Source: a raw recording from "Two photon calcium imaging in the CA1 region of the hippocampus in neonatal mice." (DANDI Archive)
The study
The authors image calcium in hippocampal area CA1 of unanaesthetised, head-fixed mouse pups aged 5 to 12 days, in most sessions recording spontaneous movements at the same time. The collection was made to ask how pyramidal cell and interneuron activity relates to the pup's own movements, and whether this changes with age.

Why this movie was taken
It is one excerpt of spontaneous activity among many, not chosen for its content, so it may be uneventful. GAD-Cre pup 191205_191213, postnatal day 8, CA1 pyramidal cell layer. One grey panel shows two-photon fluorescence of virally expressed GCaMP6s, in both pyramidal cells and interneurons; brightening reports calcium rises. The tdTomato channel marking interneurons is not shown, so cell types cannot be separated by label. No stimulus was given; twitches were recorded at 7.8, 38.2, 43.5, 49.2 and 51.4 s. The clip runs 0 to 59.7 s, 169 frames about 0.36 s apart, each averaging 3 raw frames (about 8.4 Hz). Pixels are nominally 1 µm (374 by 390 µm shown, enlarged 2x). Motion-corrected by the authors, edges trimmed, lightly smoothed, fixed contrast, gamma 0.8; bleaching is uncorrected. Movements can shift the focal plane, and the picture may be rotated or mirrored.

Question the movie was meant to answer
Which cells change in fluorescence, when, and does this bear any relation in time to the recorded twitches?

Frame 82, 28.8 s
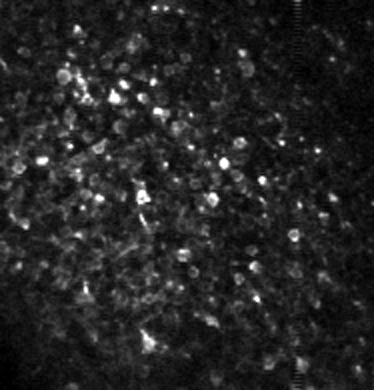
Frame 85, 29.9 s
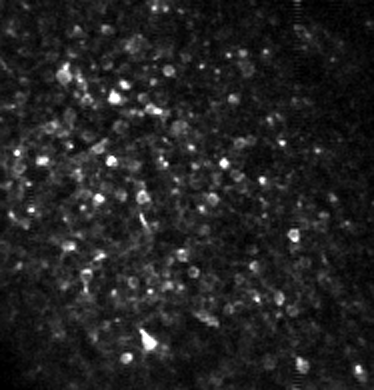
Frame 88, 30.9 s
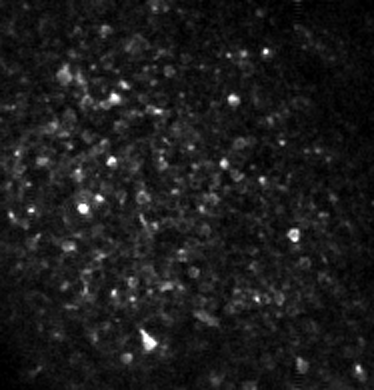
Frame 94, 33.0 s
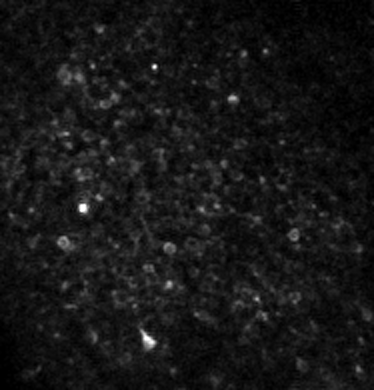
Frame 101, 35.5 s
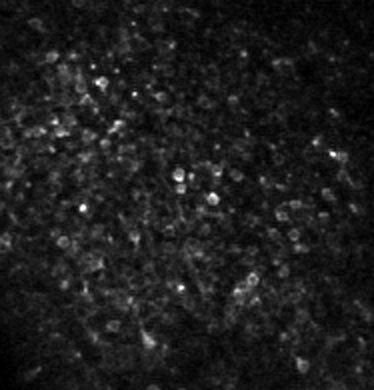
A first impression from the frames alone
The late phases of the two largest recruitments redraw some of the same structures. From about 28.8 to 31 s and again from about 39 to 42 s, many of the same structures appear in the same places: the oblique process, the diagonal streak, at least two compact somata on the far flank, and the upright profile. The streak and process are weak or absent in the sampled rising phases. The notes found no fixed assembly when comparing bouts. A late-phase subset could be hidden in such a comparison, because early and late participants are pooled. One reading is a group of neurons that fires only once a large event is under way. The rival reading is that tissue settles at a slightly different depth after each large event, exposing the same alternative slice. A faint comb-like column at the same place in both windows makes a shared registration or processing state worth excluding.

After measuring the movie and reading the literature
Late joiners overlap modestly in two hippocampal bursts
In one minute from one baby mouse, 43 of 556 bright spots (cells or cell processes) switched on late in both of the two largest bursts of hippocampal activity, where about 27 were expected, but 33 of those 43 also lit up at other times, so this is a partial overlap and not a dedicated late-firing group.

Two tests that would decide the matter could not be run: a match to a z-stack or the tdTomato image, and a count over the many bursts of the full session. What follows rests on one pair of bursts in one pup.

The clip contains two large recruitments of CA1 neurons at P8, peaking near 28 s and 39-40 s. Of the structures the first reader named, two somata and, more weakly, a thin process brighten late both times. The diagonal streak does not depend on phase, the upright profile starts earlier, and a bottom dumbbell and a right-flank streak belong to the second event only.

Counting onsets in 556 de-duplicated spots, 43 switched on late in both events where 27.2 were expected (lift 1.58; null 1.13, p=0.018). Early-early overlap was 49 against 42.1, and the mixed phases were at or below expectation. The excess holds for all 24 window starts tried, is borderline at the lowest and highest onset thresholds (p=0.045 and 0.065), and survives dropping the reader's own structures (p=0.037-0.061 across thresholds). Against it, windows were chosen after viewing, other window pairs of the same minute recur about as strongly, and the proposed image correlation shows nothing. Thirty-three of the 43 also fired outside the two events, so a group that fires only late in bursts is not supported.

A depth change is disfavoured, not excluded. The first event has no jitter; the second follows jitter around a twitch, but its late window is steady. Shared spots rise and decay like calcium transients, at staggered times. The excess is present among spots visible at rest (27 vs 19.0, p=0.045), though its lift is no smaller among those that are not.

Processing: three raw frames were averaged and lightly smoothed, which blurs onset by a frame but cannot by itself place the same spots late in bursts ten seconds apart. Excerpting matters more, since it leaves two large bursts. The comb column follows a calcium-like time course at the image edges; I infer registration ringing from a bright edge source, untested.

Elsewhere, one of four movies shows consistent late-late overlap and it is movement-rich; the others are mixed or rest on two or three spots. The source-paper passages seen do not cover phase-resolved membership. The nearest paper opened, PMC9762703, already tests recurring activation patterns in developing CA1; only the early/late split is left as new.

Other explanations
1. Chance, heterogeneous participation and post hoc windows. For: the shuffled lift is already 1.13, other windows reach 1.76, the map-wide null reaches 5.7. Against: early phases of the same bursts show no excess. Probability about 0.3.

2. Tissue settling at another depth. For: strip jitter rises before and at the 38.2 s twitch (frames 103-104, 107, 108: 0.28-0.40), just before late B; static bright spots lost reach about 0.2 near both peaks; y shifts of -0.3 px at frames 88-89 and 118-121; lift is higher, though not significant, among spots not visible at rest (1.77, p=0.07). Against: no jitter at event A (0.14; median 0.15) and low jitter in late B itself (0.11); little-varying texture matches quiet frames at 0.795 and 0.819, within other active windows (0.78-0.83); static residual correlation only 0.11. The y shift follows most late onsets, coincides with brightening of one spot (83,207), and is at most 0.18 px in sub-regions. The loss and texture measures also track activity, so they are weak tests, and none was calibrated on a known depth change. Probability about 0.1.

3. Registration or processing state (comb column, x about 297). It is strongest at the top and bottom edges and its amplitude follows a calcium-like transient at frames 80-90 and 110-117, and a smaller one near 27. I infer ringing from sub-pixel Fourier registration around a bright source at the trimmed edge. That cause was not tested (no unregistered data). Spots at x 288-305 were excluded from the main counts. Probability that it creates the overlap: under 0.05.

4. Twitch-evoked recruitment in both. For: twitch at 38.2 s just before late B; late A overlaps the window after the 49.2 s twitch (27 vs 19.0, p=0.03). Against: no annotated movement or jitter near frame 80; late A overlaps the window after the 7.8 s twitch at chance (15 vs 14.0).

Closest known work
Nearest: PMC9762703 (passages opened), two-photon imaging of mouse CA1 in vivo at P4, P11 and P18. Same: tests whether active-cell sets recur beyond shuffled data, and finds motifs, with near-random recruitment in bursts at P11. Differs: bins the whole recording and, in the passages read, does not split bursts into early and late phases. Left as new: only the phase split, in one pair of bursts at P8.

PMC4815764 (passages opened): bursts in cultured rat cortical neurons share partly similar sequences of sub-populations; electrode arrays in culture.

PMC9363116 (passages opened): source paper; synchronous events without phase-resolved membership.

Abstract or title only: PMC3704672, neurons that lead cultured bursts, the mirror case; PMC7486410, early-born GABA hub cells in hippocampus.

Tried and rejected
Image correlation of the late windows: near zero. First circular-shift null (p=0.10 and 0.15 for late-late): flawed because it let a spot's own event in window A count as a match; replaced in a check by excluding frames 70-97. Reproducible order within the late set: none (rho -0.04). The weak order correlation across all spots active in both events (rho 0.19, p=0.016) is therefore read as the early/late split only. Shared y displacement as settling: not consistent across sub-regions. Spatial clustering of shared late spots: weak (26.8 vs 30.0 px, p=0.07; p=0.24 without named structures). Late-exclusive membership: rejected for 33 of 43.

